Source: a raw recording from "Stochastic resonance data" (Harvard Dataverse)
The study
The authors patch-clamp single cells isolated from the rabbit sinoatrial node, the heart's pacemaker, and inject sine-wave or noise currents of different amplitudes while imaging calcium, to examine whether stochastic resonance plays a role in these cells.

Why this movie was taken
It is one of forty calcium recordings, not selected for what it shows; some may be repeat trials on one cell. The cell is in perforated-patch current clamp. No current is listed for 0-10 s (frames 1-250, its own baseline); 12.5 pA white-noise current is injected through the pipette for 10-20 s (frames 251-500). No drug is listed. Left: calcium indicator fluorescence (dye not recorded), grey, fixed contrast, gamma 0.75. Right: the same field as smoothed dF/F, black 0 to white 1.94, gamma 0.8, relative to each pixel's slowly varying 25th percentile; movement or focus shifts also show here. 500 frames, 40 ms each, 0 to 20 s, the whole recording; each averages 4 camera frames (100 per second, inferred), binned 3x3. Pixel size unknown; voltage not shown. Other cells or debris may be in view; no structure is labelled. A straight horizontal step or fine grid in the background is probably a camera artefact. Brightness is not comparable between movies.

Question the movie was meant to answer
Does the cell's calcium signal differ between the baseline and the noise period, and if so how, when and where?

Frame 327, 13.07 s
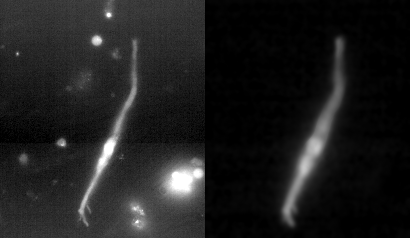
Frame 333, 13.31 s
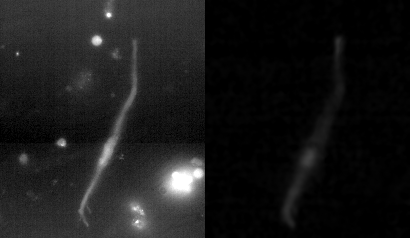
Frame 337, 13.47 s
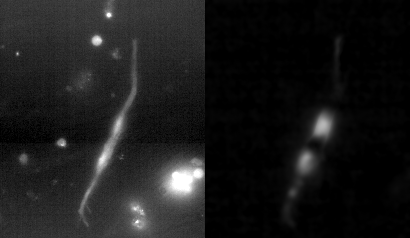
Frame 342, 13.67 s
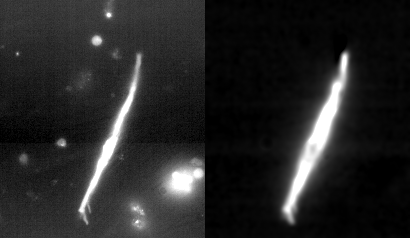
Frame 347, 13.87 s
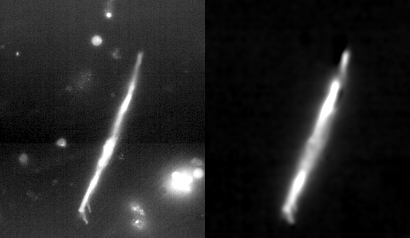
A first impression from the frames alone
The strip dark at 13.47 s is the place that flared at 13.07 s and becomes the strongest release patch at 15.51-15.63 s. Seen: the upper lobe of the late flare (13.03-13.07 s), the dark strip at 13.47 s and the strongest patch at 15.63 s overlap along the cell. The same place is thus bright, then silent while release flares on both sides about 0.4 s later, then bright again. Established: ryanodine-receptor release is followed by local refractoriness and store refilling. Inference: the late flare left a refractory strip that kept the next releases apart, so the history of release, not fixed anatomy alone, set the pattern before the second beat. The cell outline does not shift at 13.47 s, which makes a displaced edge unlikely.

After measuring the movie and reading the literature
Dark strip is probably an unreached gap
In one heart pacemaker cell, a strip that flared late in one beat was dark 0.4 s later while calcium release rose on both sides; a neighbouring place with a similar flare was already releasing again, and the same strip was dark between active neighbours three more times after longer rests, so it is more likely a gap not yet reached than a patch silenced by its flare.

No store indicator, nuclear dye, raw 100 Hz data or voltage is available, so the refractoriness claim cannot be tested directly; the indirect tests go mostly, not wholly, against it.

The observation is right. In this one cell the upper lobe of the late flare (rows 142-148, frames 325-327), the minimum at frame 337 and the strongest patch at 390-391 are the same rows. Raw and dF/F panels agree, the outline is stable to frame 337, and the strip is still decaying there, with no release seen.

The inference, that the flare left this strip refractory, is not supported. The lower lobe at row 166 had a comparable flare (1.31-1.41 times, against 1.22-1.43 at row 145) and began to release again at frame 334, about 0.32 s later. This meets the first reader's own refutation rule. A weaker focus at row 127 also refired, but its flare is absent in unsaturated edge pixels. Second, the strip lay dark between two active flanks in four episodes, and in three of them it had rested for 0.56-0.76 s; two of those are weak. A recent flare is therefore not needed for the pattern.

A simpler account (about 65%) is that release starts at preferred sites and spreads, and the strip lies between them. With fixed thresholds below saturation, the fronts reach the strip within 0.4 frame of equally distant points on the outer sides. That calcium-induced release carries this spread is inferred.

Several measurements speak the other way. The strip's next onset is the latest of the three places (0.44-0.48 s after its flare). Its flare is the largest in dF/F. At the lowest threshold the lower front crossed a little more slowly than in beat 3 (2.5 against 1.9 frames), although the slowest crossing followed the longest rest. In beat 3 the strip was reached before the upper site, so it is last in two of three local events. The strip's later releases are about 0.48 s apart. Slower local recovery keeps about 20%. Frames averaged over 40 ms, widefield depth and saturation hide delays below one frame.

None of five other movies showed the sequence by eye, but only 574 and 596 are informative; 574 shows places releasing again at 0.30-0.40 s.

The source paper (PMC13174630, read in part) reports larger local releases under noise, and the passages read do not describe this strip. The nearest opened paper, PMC3695077, already describes depletion, refilling and local releases merging into the beat. What remains is one correctly seen sequence with an over-read cause.

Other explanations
1. Refractory or unrefilled store left by the flare (first reader), about 20%. For: latest next onset (0.44-0.48 s); later strip events 0.48 s apart (390, 402, 414); largest flare in dF/F; slower crossing at one threshold. Against: y166, with a comparable flare, refired at about 0.32 s; 3 of 4 dark episodes follow longer rest; only one event with a preceding flare. Those longer-rest episodes show that a flare is not needed for darkness, not that it had no effect at frame 337.
2. Fixed low-dF/F structure (nucleus, thickness), about 8% as main cause, also a contributor. For: F0 is highest at y148 (0.42) and dF/F dips there in beats (0.85 at 361). Against: dF/F maximum at 327 and 388-390; the raw dF minimum at 337 is still decaying.
3. Chance: independently timed sites, about 5%. For: the strip releases alone at other times. Not separable with one event.
4. Motion or focus, about 2%. Against: centroid stable to 337; raw and dF/F agree.
Slow decay at y151-163 after every beat deepens the contrast on the lower side.

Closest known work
Nearest: PMC3695077 (opened by keyword passages), rabbit sinoatrial cells: store depletion by a beat temporarily interrupts local releases; refilling sets their return; early small releases grow and merge into the transient. Same: local release returns a few hundred ms after a global transient and merges into the next beat. Different: no strip between two sites, no position-specific history.
PMC11592670 (keyword passages): release-unit network of rabbit sinoatrial cells; release propagates between units of unequal size; model videos mark refractory, ready and releasing units. Different: super-resolution and model.
PMC5612473 (keyword passages): average local release period 302 ms in rabbit cells. Same: release returns within 0.4 s.
PMC13174630 (source, opened in part).
Left as new: only the description of this one sequence; no new mechanism is shown.

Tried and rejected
Refractory strip as the needed cause: not supported. My own first statements corrected: the lower flare is not clearly the largest (dF/F puts the strip first), and the y127 flare is weak and absent in edge pixels; half-rise times relied on saturated maxima, so fixed thresholds now replace them. Motion: rejected. Fixed structure: partial only. Baseline peak detection at 5 SD found few strip events because its own flicker inflates the SD; the autocorrelation peak (about 0.17 at 0.56-0.60 s) is weak.
Projection, averaging and excerpting: each frame averages four camera frames, pixels are binned 3x3, I averaged 7-9 px across the cell, and the widefield image merges depths. This cannot make the strip dark in the raw panel at 337, but it hides delays under about 40 ms, can blur neighbours into the strip at 338, and could merge separate sites at different depths into 'the same place'. The first reader's chosen stills left out the early re-release at 334-336 and the beat-free dark episodes.

